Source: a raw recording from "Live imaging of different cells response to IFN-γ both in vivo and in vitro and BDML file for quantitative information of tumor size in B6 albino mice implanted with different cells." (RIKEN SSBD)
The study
Mouse tumour lines carry an interferon sensing probe and are imaged in culture and in mice. Here IFN-γ-responsive GAS elements drive mCherry-Akaluc, a luciferase fusion.

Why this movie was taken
One of five daily sessions (days 2-6) on one cohort, so not independent replicates; this is day 2 after subcutaneous implantation of BrafV600E melanoma cells in B6 albino mice. Knockouts are in the implanted cells, not the hosts. Upper row: parental (left), Gnaq-/- (right); lower row: Ifngr1-/- (IFN-γ receptor; left), Gnaq-/- Ifngr1-/- (right). Sides are inferred from the file note, probably three positions each. Left panel: lit reference, where strong luminescence can show; right: luminescence of the same field, black-red-yellow-white, square-root scale. 109 frames, 30 s apart, 0-54.1 min; nominally 500 µm per pixel (unverified). Frames 11-18 are black filler for a pause (4.5-9.0 min), when AkaLumine-HCl was presumably injected intraperitoneally; each mouse's exact time is unknown. Change within the session mainly reflects substrate supply, not new transcription; brightness also depends on tumour size and depth. Luminescence is baseline-subtracted and smoothed, with fixed contrast not comparable between movies.

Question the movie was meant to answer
Where and when is luminescence detected around substrate injection, and does it differ between positions carrying different implanted cells?

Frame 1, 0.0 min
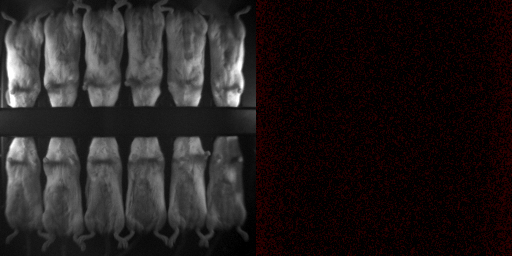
Twelve mice lie in two rows, heads toward the central bar, each carrying a two-day-old subcutaneous graft of BrafV600E melanoma cells. The hosts can make IFN-γ whichever cells they received; only the implanted cells differ. From other work, IFN-γ, this early probably from NK or other innate-like lymphocytes, binds IFNGR1/IFNGR2 on a tumour cell. JAK1 and JAK2 then phosphorylate STAT1, whose dimers bind GAS elements, here switching on mCherry-Akaluc. Akaluc emits light only when it oxidises AkaLumine, using ATP and oxygen, and its far-red light, peaking near 650 nm (PMC7666294), passes through tissue fairly well.

Substrate, once injected, should therefore reveal enzyme the cells have already accumulated. Loss of Ifngr1 tests how much of that enzyme depends on the tumour cell's own IFN-γ sensing; loss of Gnaq, which encodes the G-protein subunit Gαq, asks whether that pathway alters the response, and the double knockout whether any such effect needs the receptor.

For now the system is at its pre-substrate baseline: no graft in either row stands out, and the luminescence channel holds only scattered noise that follows no mouse's outline. This darkness says nothing yet about IFN-γ signalling, because cells full of Akaluc would also be dark without AkaLumine.

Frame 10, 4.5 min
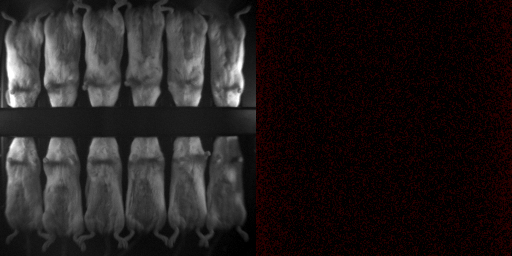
The grafts did not visibly change: through the last frame before the pause, no mouse in either row emits light above the scattered noise, and the slight excess at the field's edges is an imaging effect that crosses bodies and background alike. The mice hold the same posture, consistent with anaesthesia.

This steady baseline shows that the hosts and grafts give no detectable light of their own here, as expected if Akaluc has no AkaLumine to oxidise. Any IFN-γ signalling in the melanoma cells probably continues unseen, but making new enzyme through STAT1 and GAS-driven transcription usually takes hours, so the enzyme pool should barely change in these few minutes. Light that appears over a graft soon after the pause would therefore mainly report substrate reaching Akaluc made earlier. Parental and knockout grafts cannot yet be told apart.

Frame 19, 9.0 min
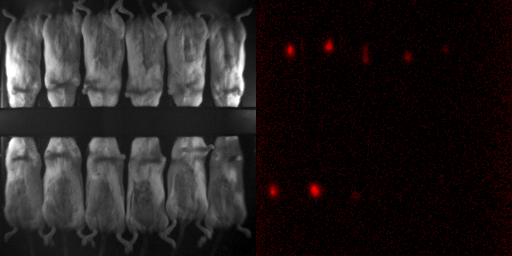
AkaLumine has probably begun reaching the grafts: after the pause, compact spots of light appear over the mid-trunk, on the same flank of each lit animal, where there was none before. Their shifted forelimbs fit handling for injection. From the peritoneum, substrate enters the blood and then tumour cells, where Akaluc oxidises it. The spots therefore probably report enzyme made before the pause.

Two parental grafts shine clearly and the third more weakly; one Gnaq-/- graft is weak, another barely visible and the last still dark. Among the Ifngr1-/- grafts, one about matches the best parental ones and the next emits nearly twice as much, so detectable Akaluc does not require the tumour cell's own IFN-γ receptor. Basal promoter activity or other cytokines acting through STATs could supply it.

The third Ifngr1-/- graft is only faint and the double knockouts are dark. Because light is weakest toward the far end of both rows, even within a genotype, staggered injection could explain much of this pattern; graft size could also contribute. Darkness now is not evidence of absent signalling.

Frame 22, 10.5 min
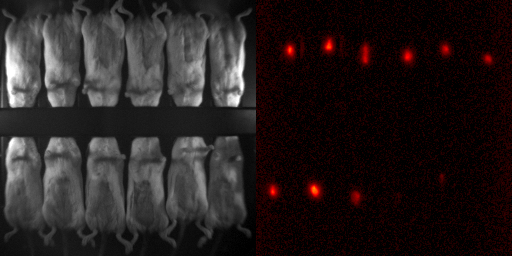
AkaLumine is still arriving in the whole cohort, and nearly every lit graft brightens steeply in these ninety seconds. The grafts lit from the start, two parental and two Ifngr1-/-, now emit about two to three times more light than at 9.0 min. Later ones multiply faster from a lower start: the Gnaq-/- grafts brighten in turn along the row, and the last goes from dark to clear in about a minute. That speed fits substrate filling cells that already hold Akaluc, since new transcription and translation would be far slower. It strengthens the case for staggered delivery and weakens the idea that losing Gnaq abolishes the reporter, although the Gnaq-/- grafts still emit only about a quarter to two thirds as much as the best parental one.

The second Ifngr1-/- graft remains the brightest of all, and the third is rising, again showing receptor-independent Akaluc. The third parental graft glows as two joined foci along the body axis, perhaps cells spread along the needle track.

Among double knockouts, the middle graft now glows weakly, the first is barely above noise and the last is dark. This order does not follow the row, so delivery, graft size or enzyme content may also differ.

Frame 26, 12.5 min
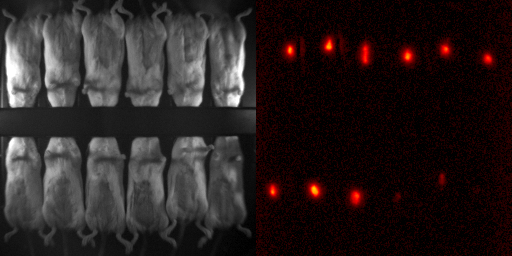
AkaLumine continues to fill every graft, with no sign yet of levelling off. The first two parental and first two Ifngr1-/- grafts, which lit earliest, each gain roughly 55 to 75% in these two minutes, which the square-root scale makes look modest. The Gnaq-/- grafts rise about two-and-a-half to threefold and the third Ifngr1-/- graft nearly fivefold, as expected if these mice simply received substrate later. The first Gnaq-/- graft now about matches the best parental ones, so losing Gnaq alone has no obvious effect on light output here.

The double knockouts differ in amount more than in timing. The middle and first grafts rise three- to fourfold, as steeply in proportion as other late grafts, yet the brighter of them emits less than a tenth of the light of the first parental graft. The last shows at most a trace above noise. Substrate therefore seems to reach the first two at an ordinary pace, and fewer surviving cells or less Akaluc per cell is plausible, through combined gene loss or simply a line with weaker reporter expression.

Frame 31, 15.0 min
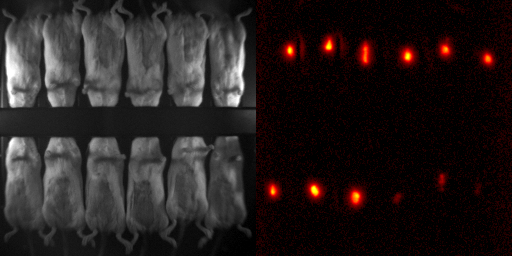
AkaLumine has now evidently reached all twelve grafts, because the last double knockout emerged from the noise at about 13.5 min and persists as a faint spot. Some living, Akaluc-containing cells are there.

Supply still exceeds clearance everywhere, since all the other grafts gain light too. Even the first two parental and first two Ifngr1-/- grafts brighten by about half in two and a half minutes, the Gnaq-/- grafts by three quarters or more, and the third Ifngr1-/- graft more than doubles, coming close to its bright neighbour.

The first and middle double knockouts also roughly double, so their cells are filling at about the same relative pace as the others, while emitting only a small fraction of the light; the square-root scale understates that gap. With substrate present in each, low enzyme content or few surviving cells becomes likelier than failed delivery, though slow uptake is not excluded for the last. Ifngr1-/- grafts match parental ones, so losing IFN-γ sensing alone cannot explain the deficit; a Gnaq–Ifngr1 interaction or a weaker reporter line could.

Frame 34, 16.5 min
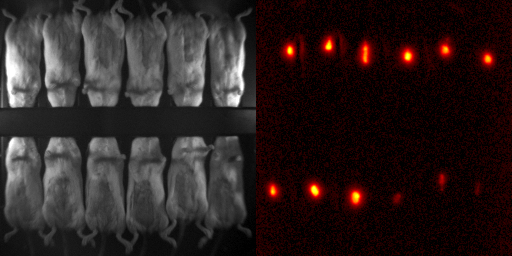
AkaLumine is still outpacing its loss in every graft, though the rise is slowing in those that lit first. In a minute and a half the first two parental and first two Ifngr1-/- grafts gain about 10 to 20%, whereas the last Gnaq-/- and third Ifngr1-/- grafts gain 30 to 40%. These two were among the later to light, so they are probably at an earlier point on the same filling curve rather than making new Akaluc.

The double knockouts rise fastest in proportion, by roughly 30 to 80%, but from so low a level that the change is easily missed. The first and last of them therefore look like late-filling grafts as well as dim ones. Late or slow uptake may explain part of their present faintness, but hardly that of the middle graft, which lit earlier and is still less than a tenth as bright as most others. Low Akaluc content or few surviving cells remains likely there.

The faint bands beside the first two parental grafts fall on the facing flanks of neighbouring mice, so they are probably graft light scattered off fur, not additional tumour cells.

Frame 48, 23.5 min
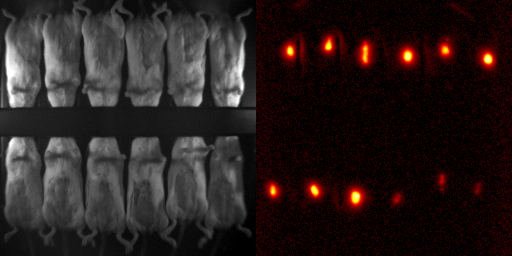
AkaLumine is still accumulating in most grafts, but in two its effect has already peaked. The second Ifngr1-/- graft, the brightest for several minutes after the pause, stops rising at about 20 min, and the middle double knockout reaches its maximum at about 21 min. Both lit early for their group, so they are probably the first in which substrate loss has caught up with supply.

The other grafts keep gaining: the parental ones by about 20 to 45%, the third Ifngr1-/- graft by two thirds, while the last Gnaq-/- graft more than doubles and now equals the first Gnaq-/- graft as the brightest of the upper row, although it was the last of that row to light. Losing Gnaq therefore does not prevent high Akaluc output. The slow approach fits substrate from the peritoneum still filling cells that already hold enzyme, though a larger or shallower graft could also shine more. The middle Gnaq-/- graft keeps a faint second focus toward the tail, perhaps a few cells along the needle track.

The first and last double knockouts roughly double as well, so slow uptake did contribute to their faintness, but all three remain far dimmer, still favouring little Akaluc or few surviving cells.

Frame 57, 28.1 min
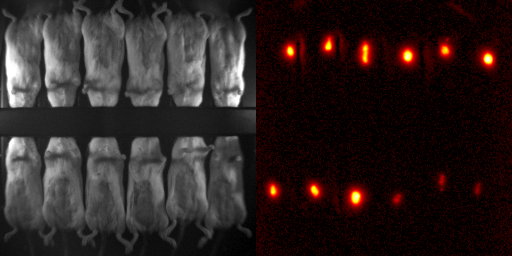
The grafts are passing through their maxima one after another rather than holding a common plateau. The second Ifngr1-/- graft and the middle double knockout have each lost about 12% since 23.5 min, so AkaLumine there is probably falling below what Akaluc can use. The first two parental, middle Gnaq-/- and first Ifngr1-/- grafts are near their peaks, changing by only a few per cent, while the third parental and the first and last Gnaq-/- grafts still gain about 10%. The first and last double knockouts gain a quarter or more.

With most grafts near their maxima, the comparison between genotypes is fairer than before, although graft size and depth still count. Parental, Gnaq-/- and Ifngr1-/- grafts overlap in light output, whereas every double knockout emits at least eight times less than the dimmest of them. Since Ifngr1-/- cells cannot sense IFN-γ yet shine as strongly as parental cells, much of the day-2 light is probably basal or driven by other cytokines. In other tumour models, primed T cells, a major IFN-γ source, usually arrive several days later, so little induction now would be unsurprising.

The middle double knockout has risen and begun to fall like a normally supplied graft while staying dim, which weakens poor uptake as its main limitation; low Akaluc content or few living cells remain likelier.

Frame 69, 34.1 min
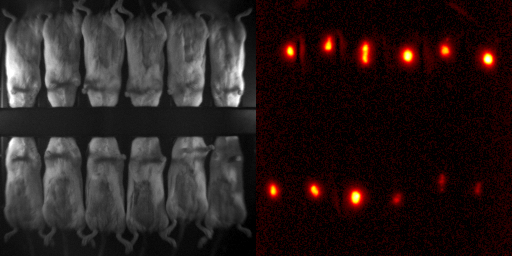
The grafts that filled first are now losing light, while those that filled last are still near their maxima. Over these six minutes the second Ifngr1-/- graft falls by about 18% and the middle double knockout by about 23%; the first two parental and the middle Gnaq-/- grafts lose 7 to 11%. The third parental and first Gnaq-/- grafts are flat, and the last Gnaq-/- graft and last double knockout still edge upward.

This staggered order points to a clock set by each mouse's substrate. A drop in oxygen or ATP under anaesthesia could also dim Akaluc, but the mice share that anaesthesia and would then be expected to fade more nearly together. In other work AkaLumine in serum has a half-life of about 40 min after intraperitoneal injection (PMC4911627), and Akaluc cells reach near-maximal light at low substrate concentrations (PMC8803776). Enzyme that stayed saturated should hold steady, so in the fading grafts substrate has probably become limiting, although gradual inactivation of Akaluc could add to the fall.

The two joined foci in the third parental graft keep their places, as expected of enzyme held inside settled cells.

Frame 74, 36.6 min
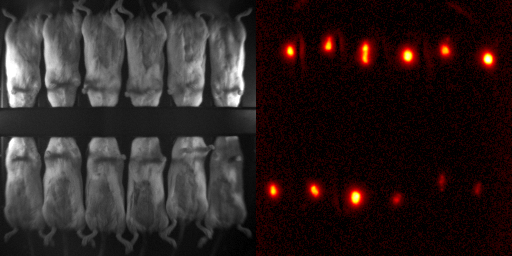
AkaLumine loss is beginning to show in most grafts, though in two and a half minutes the change is small. The second parental, second Ifngr1-/- and middle double-knockout grafts lose about 10%, most others 2 to 5%, while the last Gnaq-/- graft, the latest of its row to light, is at its maximum. The mice keep their posture, consistent with continued anaesthesia.

Among the double knockouts, the first graft is now about twice as bright as the middle one, although the middle one lit earlier. The middle graft has been fading since about 22 min while the first kept rising, so their order reversed because the two are at different points on their substrate curves. Comparing them in a single frame would therefore mislead; each graft's own peak is fairer, and by that measure the first exceeds the middle only modestly. The middle graft's light is stretched along the body axis, so its cells may be spread along the needle track. That would lower its peak brightness, making summed light a fairer comparison than the brightest point.

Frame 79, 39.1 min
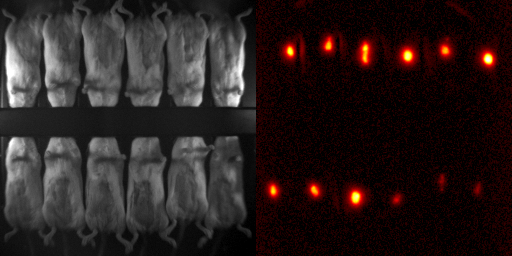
The slow loss of light continues in most grafts, probably as AkaLumine is cleared. In two and a half minutes the third Ifngr1-/- graft and its second neighbour lose about 7 to 8%, the first and middle double knockouts somewhat more, and most others a few per cent; the first parental graft does not measurably fall. The mice remain still. Oxygen and ATP in the tumour cells could also be drifting, but the fall began at different times in different mice, which fits substrate better.

This decline does not show that IFN-γ signalling is fading. Luciferase protein usually lasts many hours in cells (PMC5117186), so a STAT1 response that started or stopped during this session could leave the enzyme pool almost unchanged. The light reflects reporter made and lost over earlier hours, in however many cells survive, read out through the substrate available at that moment. The differences between grafts at their peaks therefore probably arose before imaging, and this session cannot say whether they came from promoter activity, cell survival or the reporter level of each line.

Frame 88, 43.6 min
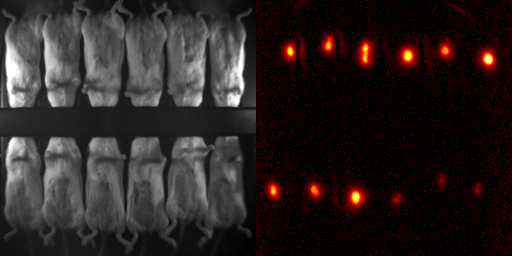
AkaLumine loss now outweighs supply in practically the whole cohort: over these four and a half minutes the grafts lose from about 1% in the last Gnaq-/- graft to about a quarter in the first double knockout. The second Ifngr1-/- graft and the middle double knockout, which peaked at about 20 to 22 min, have dropped below half of their maxima. Such a fall argues that Akaluc in these grafts is no longer saturated with substrate, so their brightness now follows delivery and clearance as well as enzyme content.

The place of the light is informative. In other work, AkaLumine causes weak emission from the mouse liver without any luciferase (PMC7660630). Here no diffuse trunk glow recurs from mouse to mouse, and even the dim double knockouts emit from compact off-midline sites comparable to the brighter grafts. Their light therefore probably comes from Akaluc in surviving melanoma cells, although baseline subtraction and the display floor could hide a faint liver signal. Nothing seen suggests tumour cells elsewhere, but small numbers would be missed.

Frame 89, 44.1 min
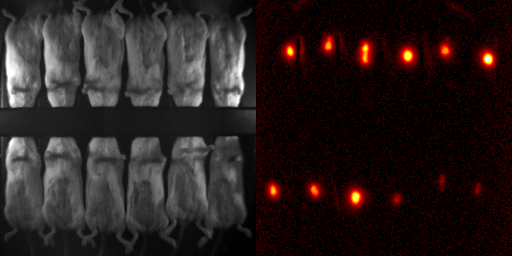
The grafts do not measurably change over this single half-minute step: all twelve, including the three dim double knockouts, keep their place, and their light differs by no more than the flicker between frames. The mice hold their posture. That is expected if Akaluc content is nearly fixed on this timescale and AkaLumine is being cleared over tens of minutes, because a decline of that pace removes only one or two per cent in half a minute.

The first double knockout, dimmed over the last interval, neither recovers nor clearly falls further. A single step cannot say whether its loss reflects substrate or living cells, but the other grafts have been fading too, which favours substrate.

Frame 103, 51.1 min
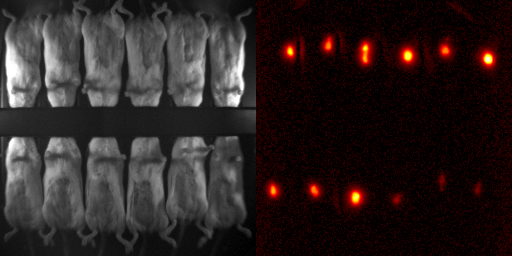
AkaLumine is now running down across the cohort: in seven minutes every graft loses light, by about 5 to 15% in most and by roughly a fifth to a quarter in the second parental and in the first and last double knockouts. The brightest grafts fade too, the third Ifngr1-/- graft by about 13% and the last Gnaq-/- graft, the last to peak, by only about 5%. A decline shared by all four genotypes points to falling substrate rather than to a change confined to one set of tumour cells, although gradual Akaluc inactivation could contribute.

The order of brightness shifts because each graft is at its own stage of this decline, but the double knockouts remain well below the other three groups. With three grafts per genotype at most, and no measure of cell number, this still cannot be read as a difference in IFN-γ signalling. Normalising to living tumour cells, or to a reporter independent of GAS elements, would be needed.

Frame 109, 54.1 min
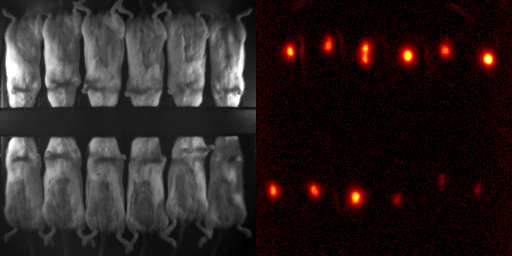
The grafts go on fading over these last three minutes, the third Ifngr1-/- graft by about 15% and most others by a few per cent. The session therefore ends with AkaLumine probably limiting the light in many of them. The last Gnaq-/- graft still gives about 90% of its maximum, the second Ifngr1-/- graft only about 40%: once the brightest, it is now as dim as the weakest parental graft. In the third parental graft the focus nearer the tail has lost little, while the one nearer the head has lost about a quarter, so supply may differ within one graft.

Light appeared only after the pause, at compact sites in all twelve mice, then rose and fell on each mouse's own schedule. At their peaks, parental, Gnaq-/- and Ifngr1-/- grafts overlap, while the three double knockouts follow similar curves at roughly a fifteenth of the others' mean. Since receptor-null Ifngr1-/- cells shine like parental ones, this day-2 light is probably largely a receptor-independent baseline. The double-knockout deficit more likely reflects few living cells or low reporter expression than lost IFN-γ sensing alone, although a Gnaq–Ifngr1 interaction remains possible.

Induction would be clearer from each graft's peak on later days: peak light per living cell rising in parental but not Ifngr1-/- grafts would point to IFN-γ acting directly on the tumour cells.

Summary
Melanoma cells grafted under the skin carry Akaluc behind IFN-γ-responsive GAS elements. They emit light only when Akaluc oxidises AkaLumine using ATP and oxygen, so substrate reveals enzyme the cells already hold. From 0 to 4.5 min no graft stood out. After the pause, at 9.0 min, compact spots had appeared in many mice, strongest toward the start of each row, probably as substrate passed from the peritoneum through the blood into the grafts. The Gnaq-/- grafts lit in turn by 10.5 min, fitting staggered injection, and by about 13.5 to 15 min all twelve grafts emitted light, the last double knockout only faintly. Each graft then rose to a maximum and declined on its own schedule. The second Ifngr1-/- graft peaked at about 20 min and the middle double knockout at about 21 min, most others between about 23 and 35 min, and the last Gnaq-/- graft at about 37 min. By 54.1 min the grafts had lost from about 10% to about 65% of their peak light. There was no common plateau: the square-root scale hides much of both the rise and the fall. The three double-knockout grafts stayed dim throughout.

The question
The movie answers where and when clearly, and the genotype comparison only partly. Light is absent through 4.5 min, present at 9.0 min in compact sites on one flank, detectable in all twelve mice by 15.0 min, and fading by the end. Because the grafts peak at different times, each graft's own maximum compares positions best. On that measure parental, Gnaq-/- and Ifngr1-/- grafts overlap, whereas the three double knockouts average roughly a fifteenth of the others. The double knockouts rise and fall much as the others do, so failed delivery is an unlikely cause. The same positions are also the dimmest in the day-3 and day-5 sessions of this cohort. The dark baseline shows that the light depends on what followed the pause, presumably substrate. The cause of the deficit remains open, because living cell number, depth and each line's reporter level are unmeasured, injection times are unknown, and genotype sides are inferred.

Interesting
1. Ifngr1-/- grafts shine like parental ones. Basal promoter activity, or other cytokines acting through STATs, may supply most day-2 Akaluc. I am fairly confident of the overlap, less of the cause. Tests: normalise to a constitutive reporter, block IFN-γ or type I interferon in the hosts, inhibit JAK in the cells, or mutate the GAS sites.

2. Grafts that fill early also peak and fade early, and the second Ifngr1-/- graft, brightest at 10.5 min, ends as dim as the weakest parental one. A fixed time point would therefore rank grafts wrongly. Substrate clearance is the likely cause, as serum AkaLumine has a half-life of about 40 min after intraperitoneal injection (PMC4911627); Akaluc inactivation or falling oxygen could add. The rise and fall are clear, the cause moderately likely. Tests: record each injection time, sample serum AkaLumine, and give a second dose late in the session to see whether the light recovers.

3. The third parental, middle Gnaq-/- and middle double-knockout grafts are elongated or split along the body axis. Cells may have spread along the needle track, exposing more of them to host tissue. In the parental graft the focus nearer the head fades while the one nearer the tail largely holds, so supply may differ along it. The shape is clear in that graft, and its cause is moderately likely. Tests: mCherry histology, and imaging immediately after implantation.

